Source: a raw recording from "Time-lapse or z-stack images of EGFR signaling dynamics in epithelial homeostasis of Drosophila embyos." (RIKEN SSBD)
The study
The authors film living Drosophila embryos on an Olympus FV1000 confocal to ask how EGFR-ERK signalling and contact with the vitelline membrane bear on epithelial integrity. The collection includes control and zygotic Egfr[f24] mutant embryos, imaged intact or after infrared laser wounding.

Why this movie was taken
It is the control for a similar lateral recording of an Egfr[f24] mutant; no wounding is mentioned for it. It shows the head and front of the trunk in lateral view. The starting stage was not recorded (about stage 10-11, inferred), and movies are not aligned by stage. Top panel (grey): Par6-GFP, marking apical epithelial cell junctions. Bottom panel: the same field, Par6-GFP in green and histone-RFP (chromatin) in magenta. Both are maximum projections of 37 planes 0.5 µm apart, so depth is lost. 73 frames, one every 5 min, 0 to 360 min; 0.375 µm/pixel in the source caption. Six wholly black frames are missing time points. Focus range was shifted during recording, so some changes may not be biological. Smooth green surface haze is probably vitelline membrane autofluorescence. Lightly smoothed, fixed contrast, no bleaching or drift correction.

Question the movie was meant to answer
How do the epithelial junctions and nuclei of the head and front trunk behave over six hours in a control embryo, for comparison with the EGFR mutant?

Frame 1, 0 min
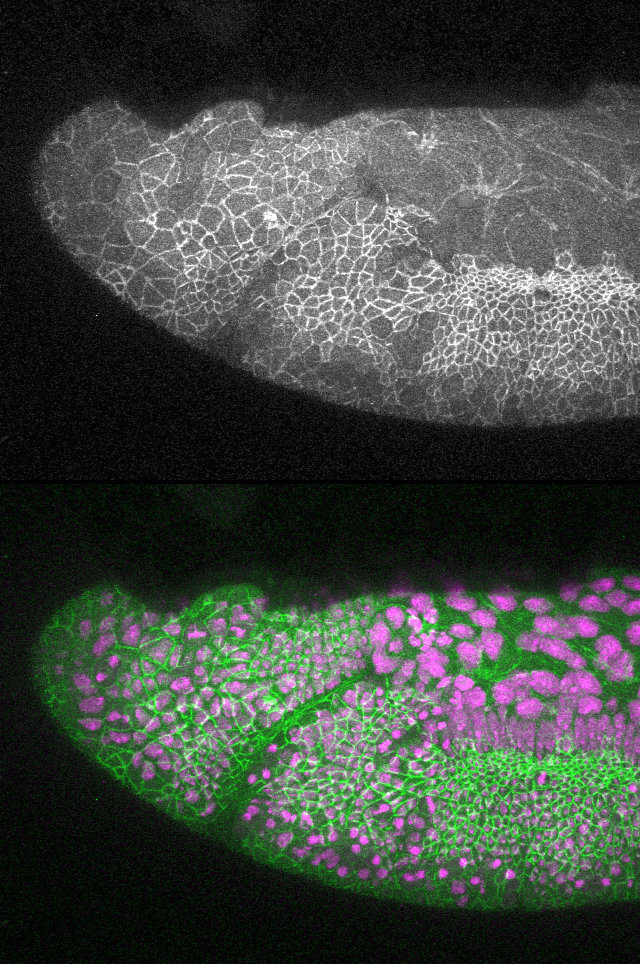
This is the outer epithelium of a *Drosophila* embryo, one cell thick and sealed by apical junctions that Par6-GFP outlines, while histone-RFP reports nuclei and condensed chromosomes. Such a sheet must divide, fold and later lose cells without opening. In other work, EGFR-ERK signalling supports epithelial integrity and cell survival; this control provides the normal course against which Egfr mutant junctions and nuclei can be compared.

The sheet is now continuous but already regionalised. Lateral trunk ectoderm forms a dense mesh of small apices, and along its dorsal edge tall nuclei stand side by side, as expected of columnar cells seen obliquely. Dorsal to it, large, flattened nuclei and sparse, stretched Par6 outlines mark the probable amnioserosa, a squamous tissue. An oblique groove, probably the cephalic furrow, separates head from trunk; if so, the embryo may be younger than the inferred stage 10-11.

Head cells have broader, uneven apices, and some cells there and beside the furrow hold compact or bar-shaped chromatin, suggesting mitosis in local domains. Ventrally, compact nuclei sit in larger, faintly outlined cells, which could be dividing, although depth and focus also weaken Par6 there. One frame cannot separate mitotic from dying nuclei.

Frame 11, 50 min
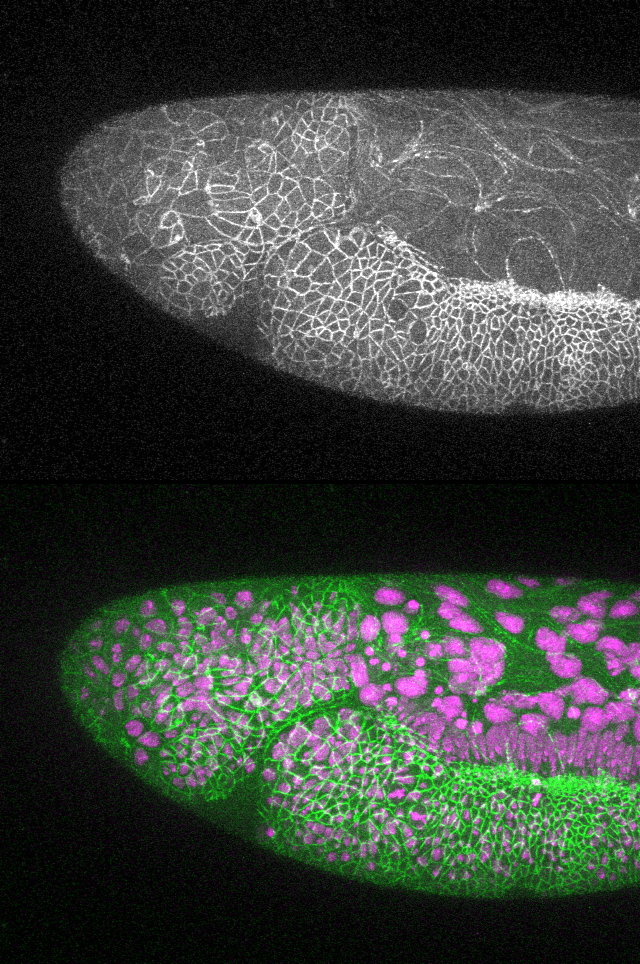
The lateral and ventral trunk ectoderm is finishing one round of division while staying sealed. The compact ventral and lateral chromatin figures of the first frame fall by about half within 5 min, many giving way to rounder, paler nuclei, and the last clear ventral bars and ragged plates lie toward the ventral margin at 25-30 min. A closed mesh of small apices replaces the large, faint cells. So quick a turnover supports mitosis, rather than death, for most of them. Scattered rounded cells with condensed chromatin still divide just behind the furrow.

The head-trunk boundary is also remodelling. Cells behind the furrow broaden their apices, the groove opens into a notch ventrally, and a compact patch of small head cells gathers in front of it. Folded tissue is probably returning to the surface, though focus and a shifting embryo could contribute. The dorsal dip behind the head narrows through 35 min and is filled by 50 min.

Small round chromatin bodies persist among the large dorsal nuclei, some of which clump together. They could be dying cells, haemocytes or yolk nuclei; the projection cannot distinguish these.

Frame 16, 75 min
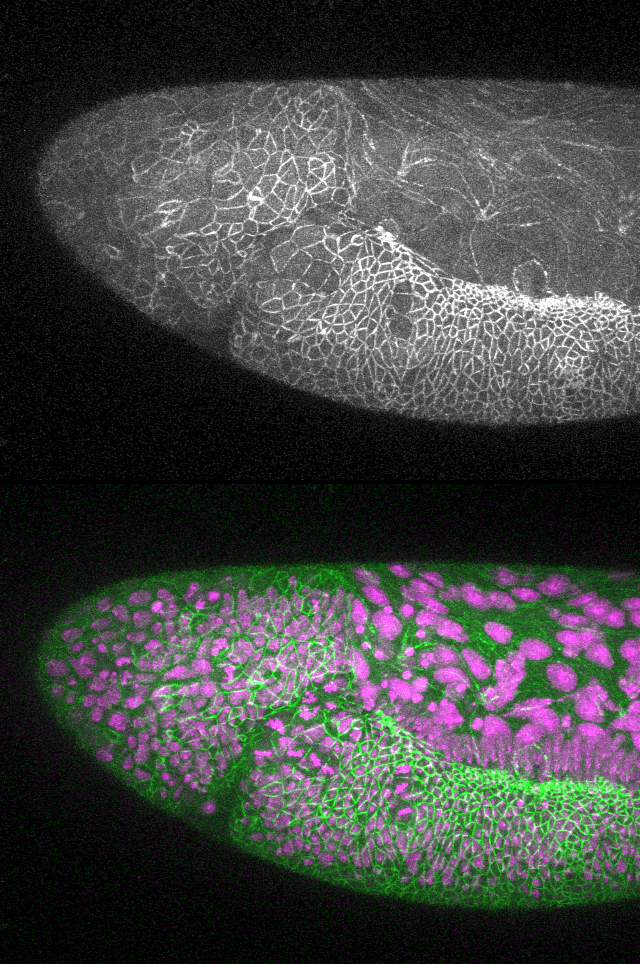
A second, localised wave of mitosis now starts in the anterior trunk ectoderm, while the lateral mesh farther back stays mostly interphase. Just behind the head-trunk furrow, the cells that had broadened by 50 min still hold diffuse nuclei at 60 min; their chromatin condenses from about 65 min and forms bars, probably metaphase plates, by 75 min. Their earlier widening was therefore probably at least partly mitotic rounding, rather than only unfolding as I suggested.

A smaller lateral group slightly farther back holds condensed figures from 60 min onward, with bars and closely paired masses at 70 min that suggest some cells are separating chromosomes. The dark, round areas in the Par6 mesh there contain this chromatin, so they are enlarged dividing cells rather than breaches. Neighbours keep a continuous outline around them, as a sheet must to divide without leaking.

Dorsally, the large nuclear clump loosens into elongated nuclei, probably through slow tissue or yolk movement. Par6 fades over the head, but the focus change near 70 min prevents reading this as junction loss.

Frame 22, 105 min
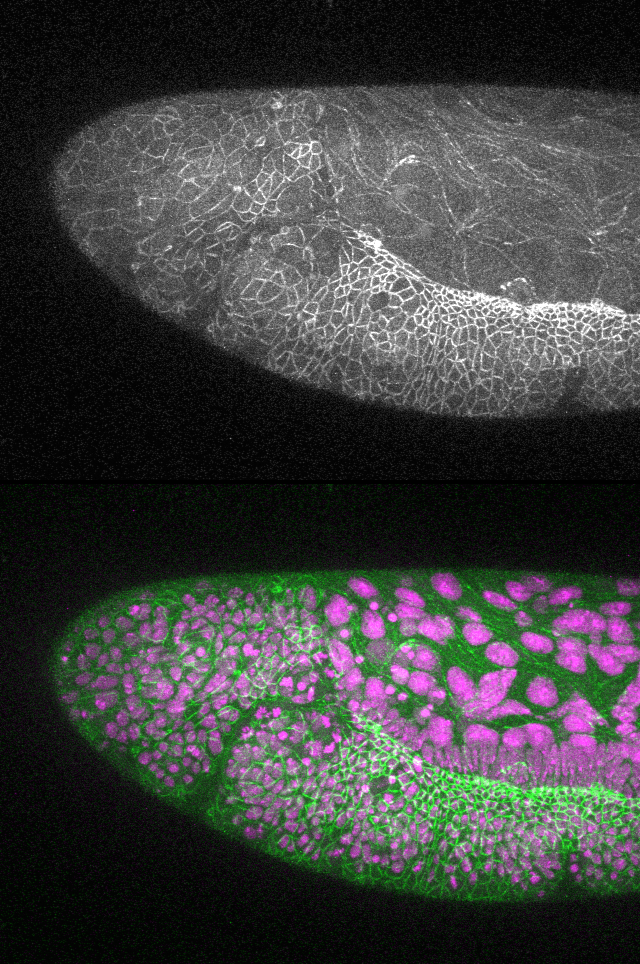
The mitotic wave in the anterior trunk is completing while division moves into neighbouring territory. Behind the furrow, cells hold metaphase-like bars through 80-85 min, then mixed bars and small dense masses at 95 min. By 105 min small, rounded, probably daughter nuclei predominate, and finer Par6 outlines begin to partition the once broad apices, so new junctions are probably assembling as cytokinesis finishes. The lateral group divides less synchronously: its enlarged apices become fewer, but chromatin figures recur there through 105 min.

Ventral trunk cells now look broader and more faintly outlined, many with compact chromatin from about 95 min, which suggests entry into another division. In the ventral head, clustered small nuclei likewise suggest recent division.

Farther back, an infolding deepens. A small dark dip, already visible beneath a patch of tightly packed, Par6-outlined apices at 65-80 min, lengthens by 85 min into a notch reaching the ventral margin and persists. Nuclei part on either side and fan around its top, as they would around a bending sheet. Constricting apices have probably started a segmental groove or an early invagination. The bordering outlines argue against a tear, but the projection cannot exclude one.

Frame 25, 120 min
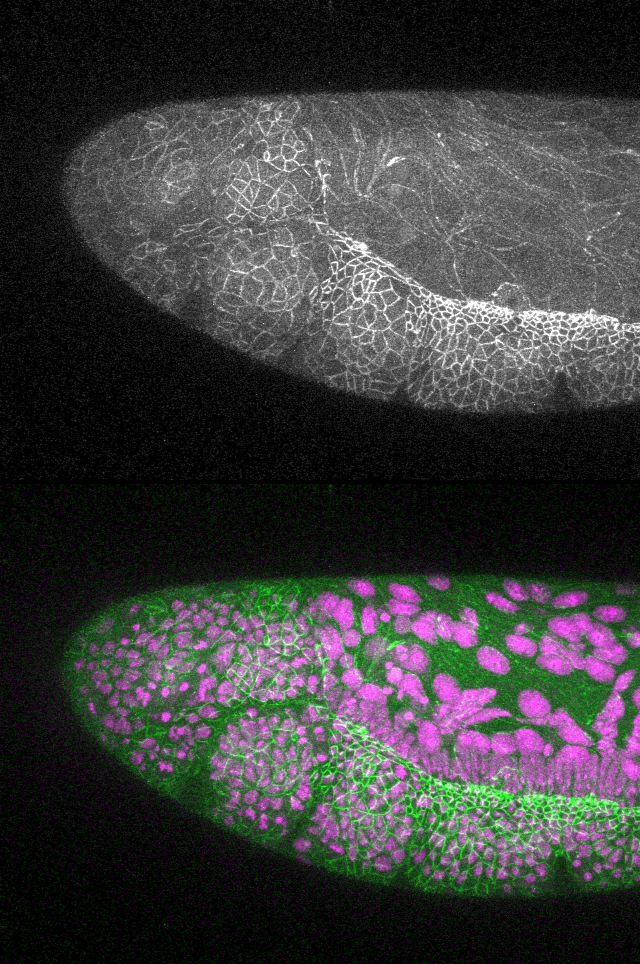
The anterior trunk ectoderm is now folding into segment-like lobes as its divisions finish. The domain behind the head-trunk furrow rounds into a dome, and by 115-120 min a new groove separates it from the tissue behind. These are probably forming gnathal segments, which would fit the inferred stage 10-11. The notch farther back persists as a wedge bordered by continuous mesh. A second indentation between it and the new groove strengthens the case for segmental folding over a tear.

Just behind the dome, cells that show condensed, bar-like chromatin at 110 min mostly hold rounder, more diffuse nuclei by 120 min. The last conspicuously swollen lateral apex, still round at 115 min, is then replaced by ordinary outlines, so its cell has probably divided without opening the sheet. Scattered compact figures persist ventrally, so division there is less synchronous.

Par6 outlines sharpen in the dorsal head but fade near the tip; tissue rotation or focus could explain both.

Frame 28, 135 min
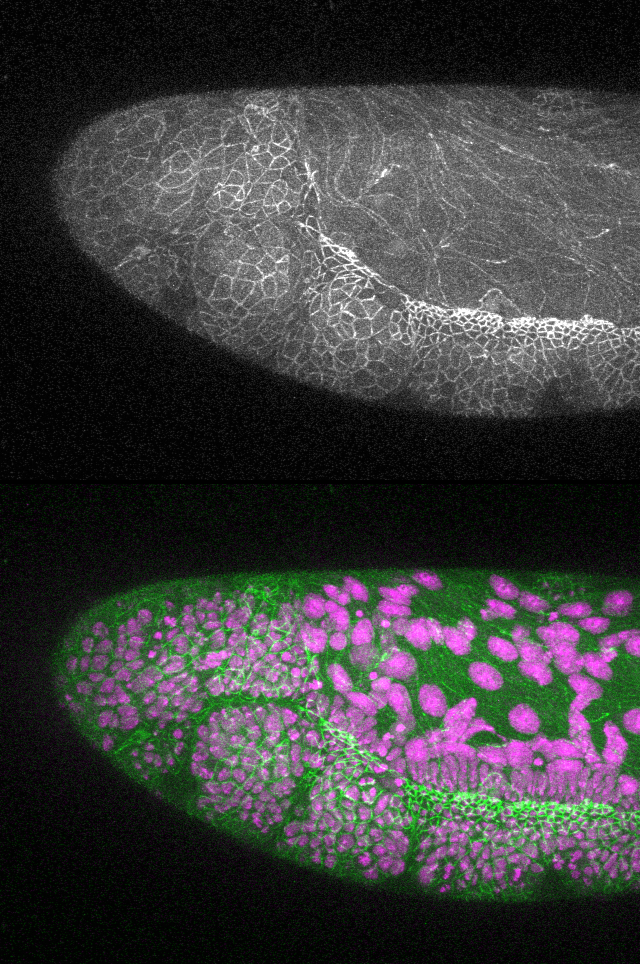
The anterior ectoderm is deepening its segment boundaries while the last divisions finish in small groups. The groove behind the second lobe, shallow at 120 min, reaches up toward the dorsal margin by 135 min and now sets that lobe off from the tissue behind. Par6 outlines run up to both sides of it, so the cells are probably folding inward as a joined sheet, which strengthens the reading of these lobes as gnathal segments.

Division continues locally. Beside the posterior notch, cells hold irregular, condensed chromatin at 125-130 min, and most neighbouring nuclei are small and separate by 135 min. In the dorsal part of the second lobe, a few rounded cells carry compact or paired chromatin at 135 min, probably in mitosis.

Head nuclei, many small and dense at 120 min, become larger and more diffuse, consistent with re-entry into interphase. Par6 outlines return near the tip, so their earlier fading was probably focus or rotation rather than junction loss.

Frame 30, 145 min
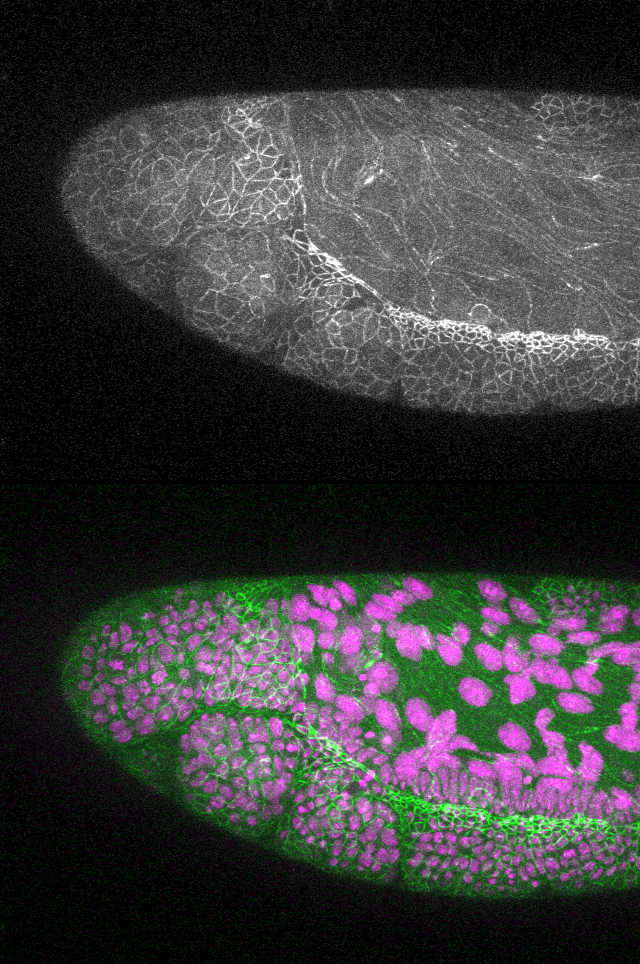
The embryo has probably rolled slightly, bringing more dorsal tissue into view, so part of this change is viewpoint rather than shape change. The whole dorsal ectoderm margin sits farther toward the ventral side by 145 min. A patch of small, Par6-outlined cells also enlarges at the dorsal edge of the amnioserosa: probably the tip of the extended germ band or the opposite flank. The posterior notch, open at 140 min, is gone at 145 min and the mesh there is continuous. It may have closed, but rolling out of view is as likely. The small-celled patch ahead of the first gnathal lobe vanishes similarly.

The first two lobes stay distinct, with sharp grooves between them. Trunk nuclei, crowded and irregular at 135 min, look rounder and better separated, consistent with interphase. A few compact figures in the head and trunk suggest that isolated cells still divide. No breach in the sheet is evident.

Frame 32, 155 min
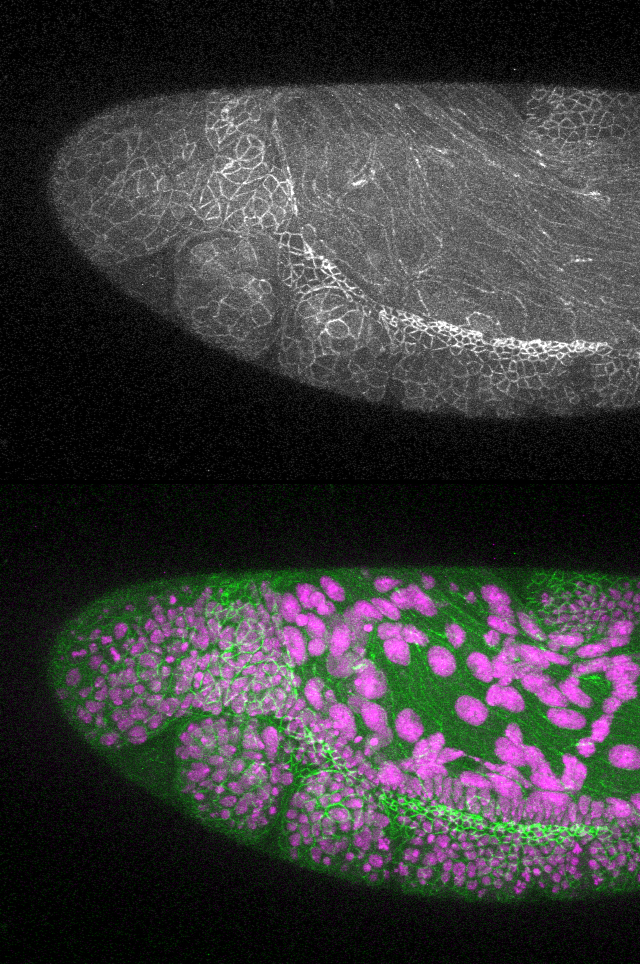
The ventral trunk ectoderm is dividing again, so the 145 min lull was brief. Its nuclei were mostly round and diffuse then, but clustered or paired dense chromatin masses appear by 150 min, and small compact figures remain at 155 min, best read as asynchronous mitosis, though some could be dying cells. Par6 outlines grow faint and patchy around these cells, as expected if they round up, although surface tilt would also weaken them.

In the second gnathal lobe, broad, rounded apices with strong outlines emerge dorsally from 150 min, while many nuclei beneath stay diffuse. These cells may be rounding before division, or their apices may have turned to face the objective. A few head cells also carry short, dense chromatin bars, probably metaphase plates.

More small cells appear beyond the amnioserosa, whose far border shifts forward only about as much as the head tip. Continued rolling explains this better than active germ-band movement. The lobes remain bordered by joined cells, with no clear breach.

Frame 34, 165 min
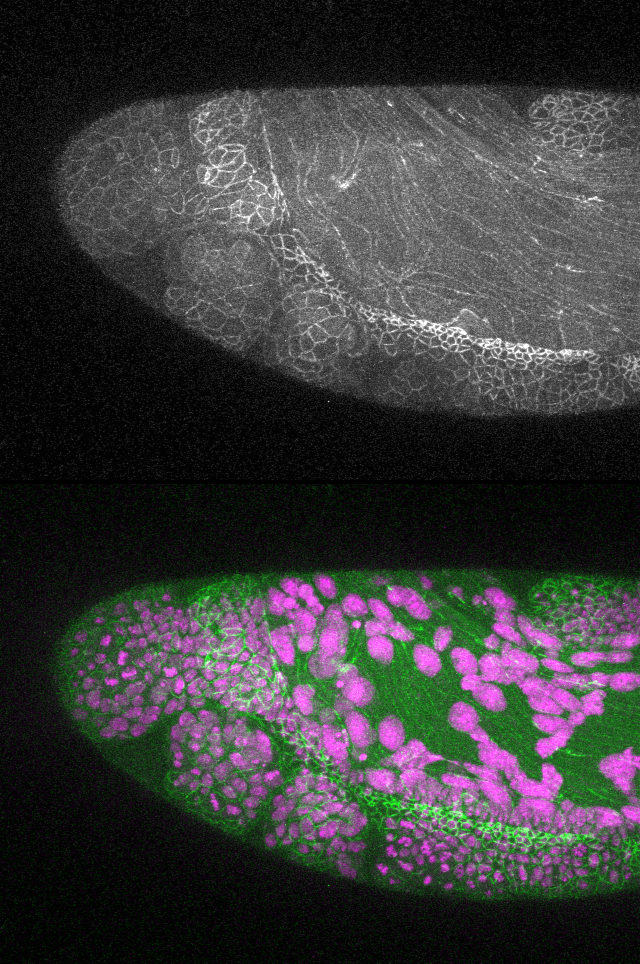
A new bout of mitosis is gathering in the trunk ectoderm just behind the second gnathal lobe. Its nuclei were mixed at 155 min, but by 165 min many hold dense, irregular or bar-like chromatin beneath faint Par6 outlines, while cells farther back keep rounder, more diffuse nuclei in a closed mesh. Such a regional boundary suggests locally timed division. Several head cells also carry short chromatin bars at 165 min, probably metaphase plates.

The groove behind the second lobe widens, sharpening its separation from the trunk. The lobe's broad apices persist over mostly diffuse nuclei, so the imminent rounding for division I considered now looks less likely than doming or a changed viewing angle.

The lobes and amnioserosa shift slightly headward while the head tip draws back and the small-celled dorsal patch stays nearly in place. Tissues are therefore moving relative to one another, not only rolling; early germ-band retraction is possible but unproven. No breach is evident.

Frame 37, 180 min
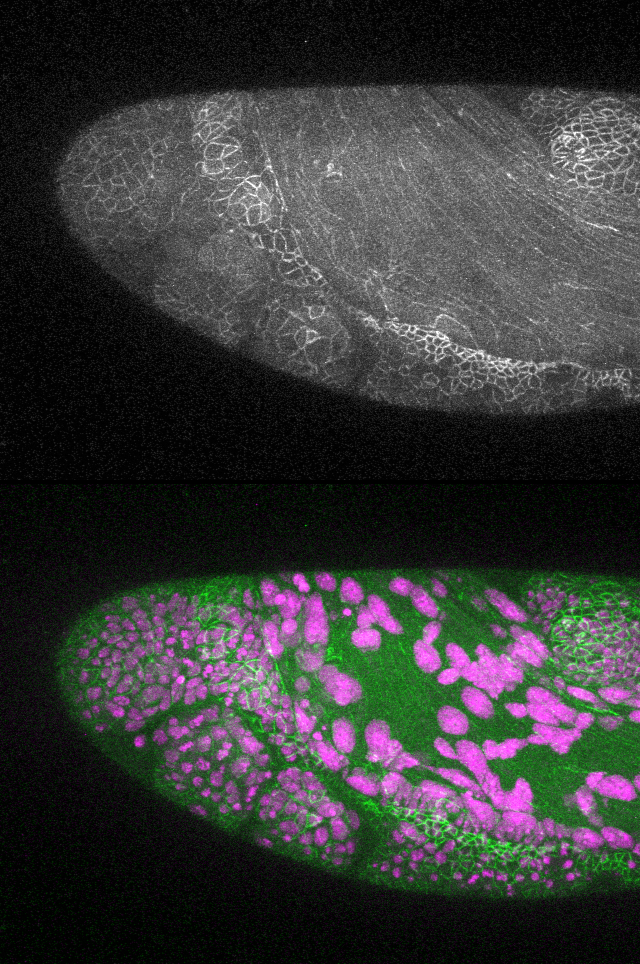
Mitosis sweeps backward through the trunk ectoderm. Behind the second gnathal lobe, where chromatin was condensed at 165 min, many nuclei are rounder and paler by 180 min, while bars and compact masses spread to more posterior, ventral cells from 170-175 min. Par6 reports small round apices there and a dark gap near the dorsal margin; compact chromatin beside the gap favours rounded, dividing cells over a breach, though a re-forming segmental notch is possible. In the head, bars give way to many small nuclei, consistent with completed divisions.

The small-celled patch beyond the amnioserosa grows toward the near flank, and its rounded end shifts slightly rearward as the gnathal lobes creep headward. This favours the germ-band tip and early retraction, but rolling could still expose more of it. By 180 min its cells form a concentric, brightly outlined whorl, perhaps a curved tip or a forming pit.

A compact chromatin body in the groove ahead of the first lobe could be a dying cell or haemocyte.

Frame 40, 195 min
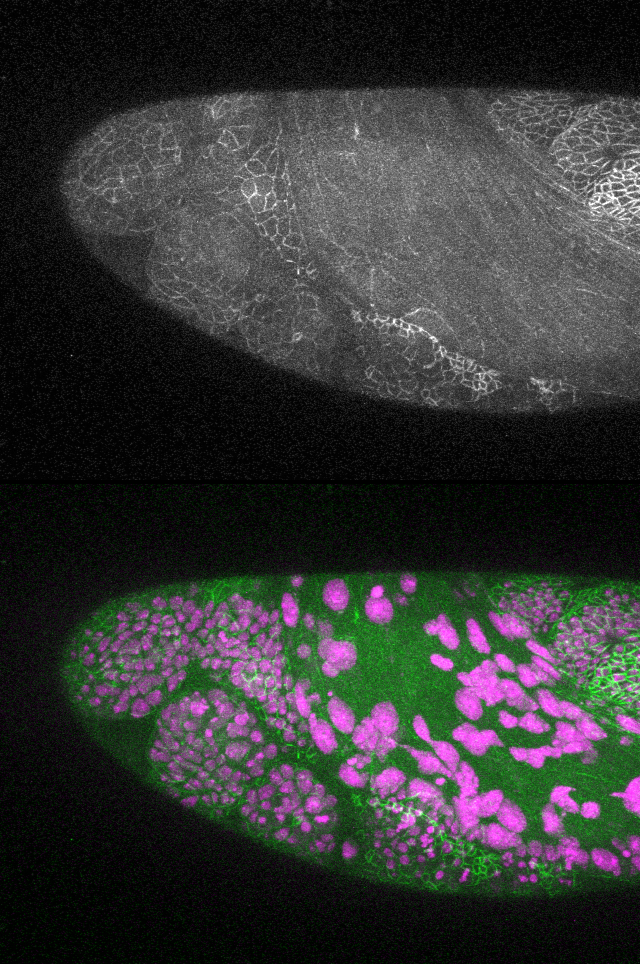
Mitosis in the anterior ectoderm is winding down from the head backward. In the head and first gnathal lobe, the small dense chromatin of 180 min gives way to fuller, evenly spaced interphase nuclei by 195 min. The second lobe still shows condensed figures around 190 min and fewer by 195 min. Behind it, trunk cells keep compact or bar-like chromatin, so division there is unfinished.

The grooves around both lobes widen as the lobes creep headward. The trunk gap near the dorsal margin persists and seems to shift with them, which now favours a segmental groove over rounded cells.

The probable germ-band tip is moving as a folded sheet. Its bright Par6 whorl travels about 13 µm rearward and 23 µm toward the near flank between 180 and 195 min, and a second lobe coming into view beside it also shifts rearward. A separate front patch meanwhile emerges from the dorsal side and reaches farther headward, probably exposed by rolling. Within the second lobe, wedge-shaped apices converge from 190 min on a small dark centre, best read as a forming or existing pit. Sliding past the far flank suits rolling, whereas the rearward component, while the gnathal lobes go headward, suits early retraction.

A compact chromatin body in the groove behind the second lobe could be a dying cell or haemocyte.

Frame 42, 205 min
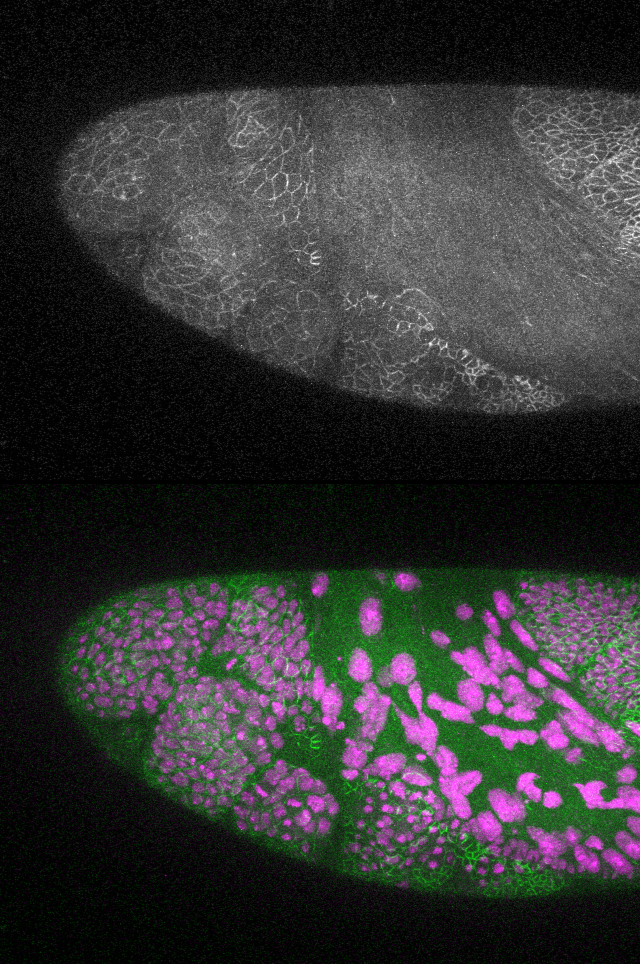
The probable germ-band tip is now retreating, strengthening the case for early retraction. Its front border moves rearward through 200 and 205 min while the gnathal lobes creep slightly headward. The dark pit and its ring of converging apices keep their form as they travel, about 5 µm rearward and 7 µm toward the near flank per 5 min through 200 min, and have left the imaged field by 205 min. So regular a path suggests a stable invagination carried with the tissue. It could be the hindgut opening or a developing posterior pit. Spindle-shaped nuclei, probably amnioserosa, line the tip's edge, consistent with this tissue being drawn along or deformed as it spans the widening space. Rolling may contribute.

Dorsal head ectoderm spreads toward the amnioserosa, its Par6-outlined cells becoming broader and longer. The string of small apices joining it to the lobes thins to an isolated cluster by 205 min; infolding or viewing angle is likelier than rupture.

Behind the second lobe, the next lobe rounds up and its bright dorsal row of junctions becomes patchier, while many small, compact chromatin masses remain, probably dividing or newly divided cells. The trunk gap farther back is largely replaced by mesh, so my groove reading there is less secure.

